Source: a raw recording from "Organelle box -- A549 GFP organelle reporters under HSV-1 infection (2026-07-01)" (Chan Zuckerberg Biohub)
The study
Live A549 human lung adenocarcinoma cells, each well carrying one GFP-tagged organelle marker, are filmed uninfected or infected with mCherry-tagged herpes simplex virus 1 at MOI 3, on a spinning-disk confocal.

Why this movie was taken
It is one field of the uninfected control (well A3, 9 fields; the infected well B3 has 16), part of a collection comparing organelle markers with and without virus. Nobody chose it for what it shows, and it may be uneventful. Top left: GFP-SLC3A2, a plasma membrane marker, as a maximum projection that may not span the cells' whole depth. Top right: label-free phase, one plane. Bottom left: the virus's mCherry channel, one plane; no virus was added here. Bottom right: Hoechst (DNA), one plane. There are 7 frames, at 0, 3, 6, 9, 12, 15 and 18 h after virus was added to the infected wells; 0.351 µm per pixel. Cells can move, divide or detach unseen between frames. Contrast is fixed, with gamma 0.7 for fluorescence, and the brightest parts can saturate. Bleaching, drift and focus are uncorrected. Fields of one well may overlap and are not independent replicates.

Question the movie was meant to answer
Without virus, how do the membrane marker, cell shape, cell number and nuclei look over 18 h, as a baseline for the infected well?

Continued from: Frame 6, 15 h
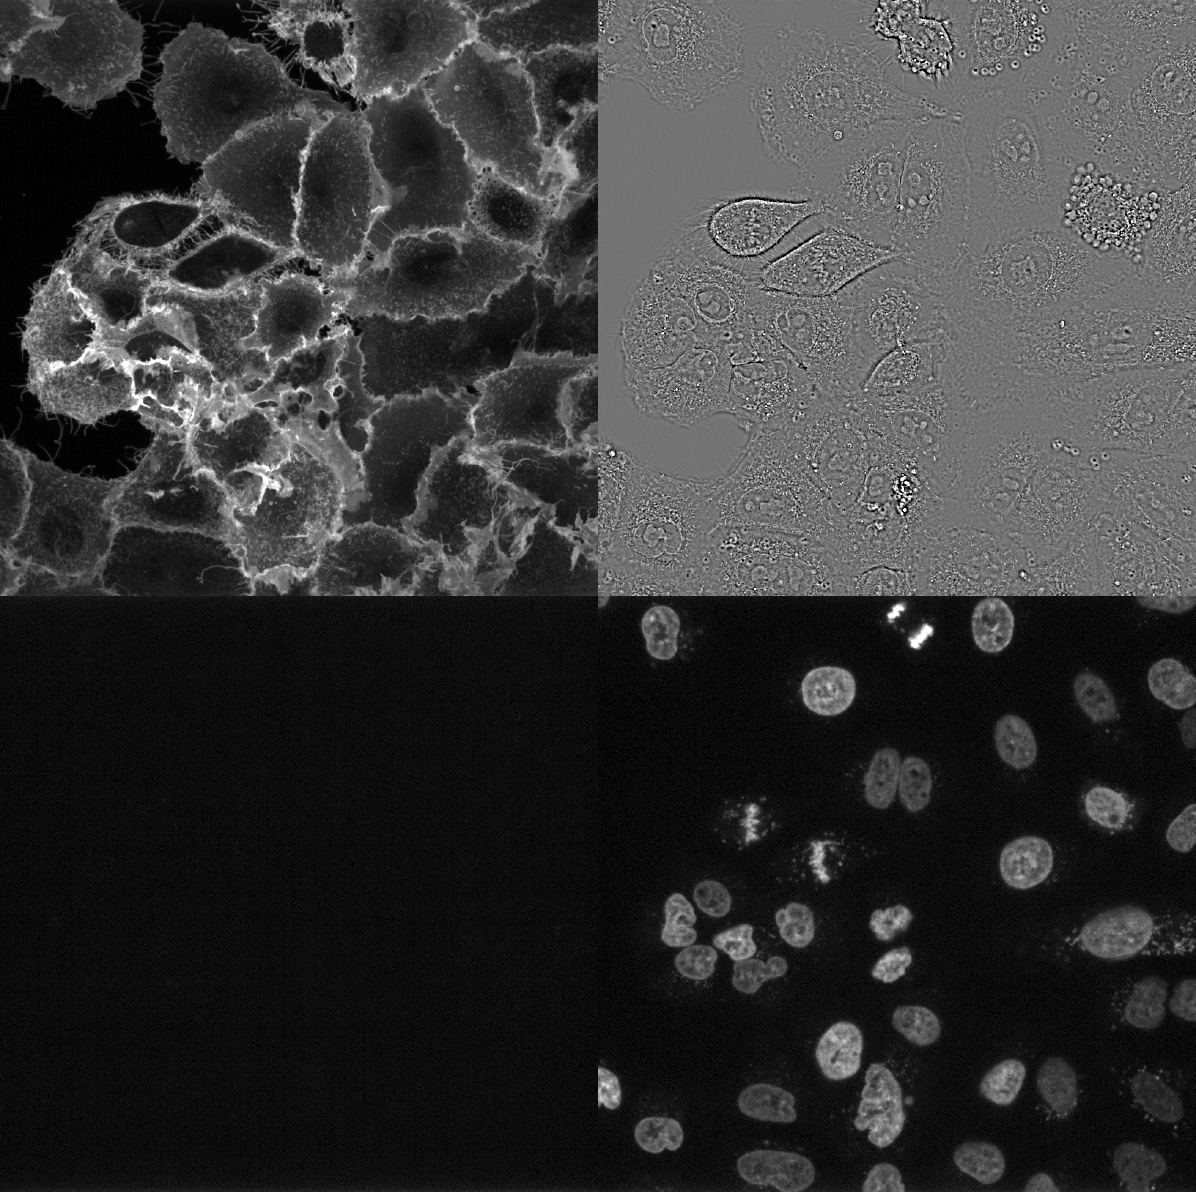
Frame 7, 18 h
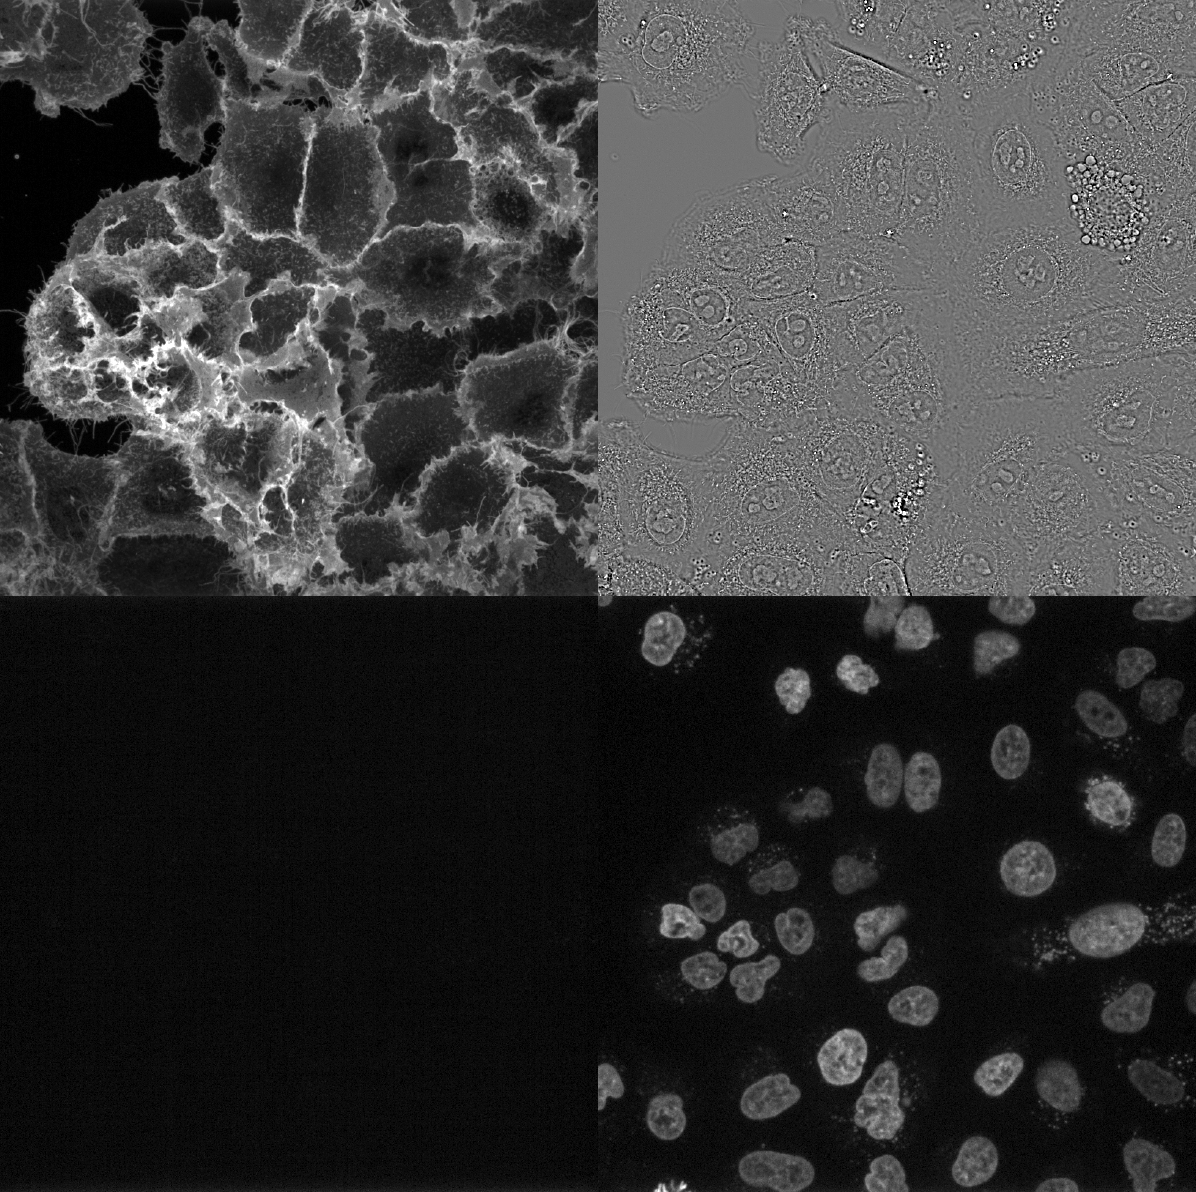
The 15 h mitoses have finished, and their daughters are rebuilding nuclei and adhesion. The two metaphase cells atop the island have become four interphase nuclei, placed as two pairs along the mothers' long axes, supporting the predicted spindle orientation. These daughters have flattened, with new SLC3A2-lined contacts replacing the retraction fibres. The dark interiors have filled back in, supporting cell height rather than marker loss. The upper-edge pair and the textured pair beside the island also have larger interphase nuclei.

Division continues: the upper-sheet migrant has become two small cells, each with about half the mother's Hoechst signal, still joined by SLC3A2-lined strands. A nucleus near the upper right has probably divided too, its two successors meeting at a fresh, straight contact in phase, and condensed chromosomes appear at the lower edge.

In the island the necked lobe persists on the 6 h mitosis's daughter, while the formerly budded nucleus is compact, favouring deformation. The once-blebbed cell is broader, with a nucleus of about 220 µm², twice its area at 0 h, though its margin is still vacuolated. Nuclear Hoechst is dimmer than at the start, probably from bleaching or dye loss as well as division. mCherry stays empty, so this field's baseline is proliferation, crowding and retained surface SLC3A2, with occasional stressed cells even without virus.

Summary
A549 carcinoma cells spread, crawl, divide and rebuild contacts until islands merge into a sheet. SLC3A2, which pairs with amino-acid transporters and integrins in other work (PMC10562705), marks their surfaces, contacts and retraction fibres. From 0 to 6 h, cells spread into open substrate and joined neighbouring islands. Within one island, a cell in mitosis at 3 h had become two daughters by 6 h, a neighbour was dividing at 6 h and a third at 9 h. Daughters respread with new SLC3A2-lined contacts. No mitosis was seen at 12 h. At 15 h, two neighbours were in metaphase and another cell was in anaphase or telophase; by 18 h the two neighbours had become four interphase cells. A migrant also divided, and condensed chromosomes sat at the lower edge. A rounded, blebbed cell relaxed its compact nucleus by 9 h and respread by 12 h. Nuclei in view rose from about 28 to 48. About 14 seen or inferred divisions explain most of that, and cells entering past the edges probably explain the rest. Counting all new nuclei gives a doubling time near 23 h, and divisions alone about 30 h; untreated A549 took 23.6 h in one study (PMC7781920).

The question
Partly. For this field the answer is clear: without virus, nuclei increased by about 70%, cell cover rose from about 61% to 92% of the field, and SLC3A2 stayed on surfaces and contacts, with similar median signal over covered area at 0 and 18 h. It looked strongest in crowded regions, where folded or overlapping membranes could explain this without more protein. Most nuclei stayed intact, many lobed. Condensed DNA was mostly mitotic (3, 6, 9, 15 and 18 h), but two dense, bright nuclei at 0 h were not: one in the blebbed cell and one grooved nucleus in a granule-laden cell, and both later enlarged and dimmed. Rounding was mostly mitotic and reversible (15 to 18 h), so neither rounding nor dense DNA alone should count as viral damage. Median nuclear Hoechst intensity fell by about 45%. The undivided broad cell's total also fell by about a third, so bleaching or dye loss contributes and dimmer Hoechst alone is not a viral effect. mCherry stayed nearly empty. Three other fields of this well also gained nuclei and cover and lost Hoechst, but they are not independent replicates. The 3 h gaps and edge crossings remain limits.

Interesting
1. The two neighbours in metaphase together at 15 h probably descend from adjacent elongated nuclei seen from 0 to 12 h. They may be sisters with inherited cycle timing, though chance or shared local cues could also explain it. Confidence is low to moderate. Filming every 10 minutes over two generations with a FUCCI reporter would test it.

2. At 0 h, nearly all of about 20 faint mCherry specks lie over Hoechst-stained structures, notably puncta in the very broad cell and the island, and most have faded by 3 h although the Hoechst puncta remain. This favours autofluorescent lysosomes, perhaps containing lipofuscin, that could mimic weak viral signal. The broad cell also showed no division, suggesting possible senescence. Confidence is moderate for lysosomes and low for senescence. LysoTracker, p21 and β-galactosidase staining would test these.

3. The blebbed cell's compact DNA became a smooth, interphase-like nucleus by 9 h and doubled in area by 18 h (about 100 to 220 µm²), while SLC3A2 came to outline a spread cell with contacts by 12 h. It probably recovered from stress, as stressed neuronal cells can from blebbing and nuclear condensation (PMC10329692), although an underlying neighbour could mislead. Confidence is moderate. Z-stacks with annexin V and a caspase-3 reporter would decide.

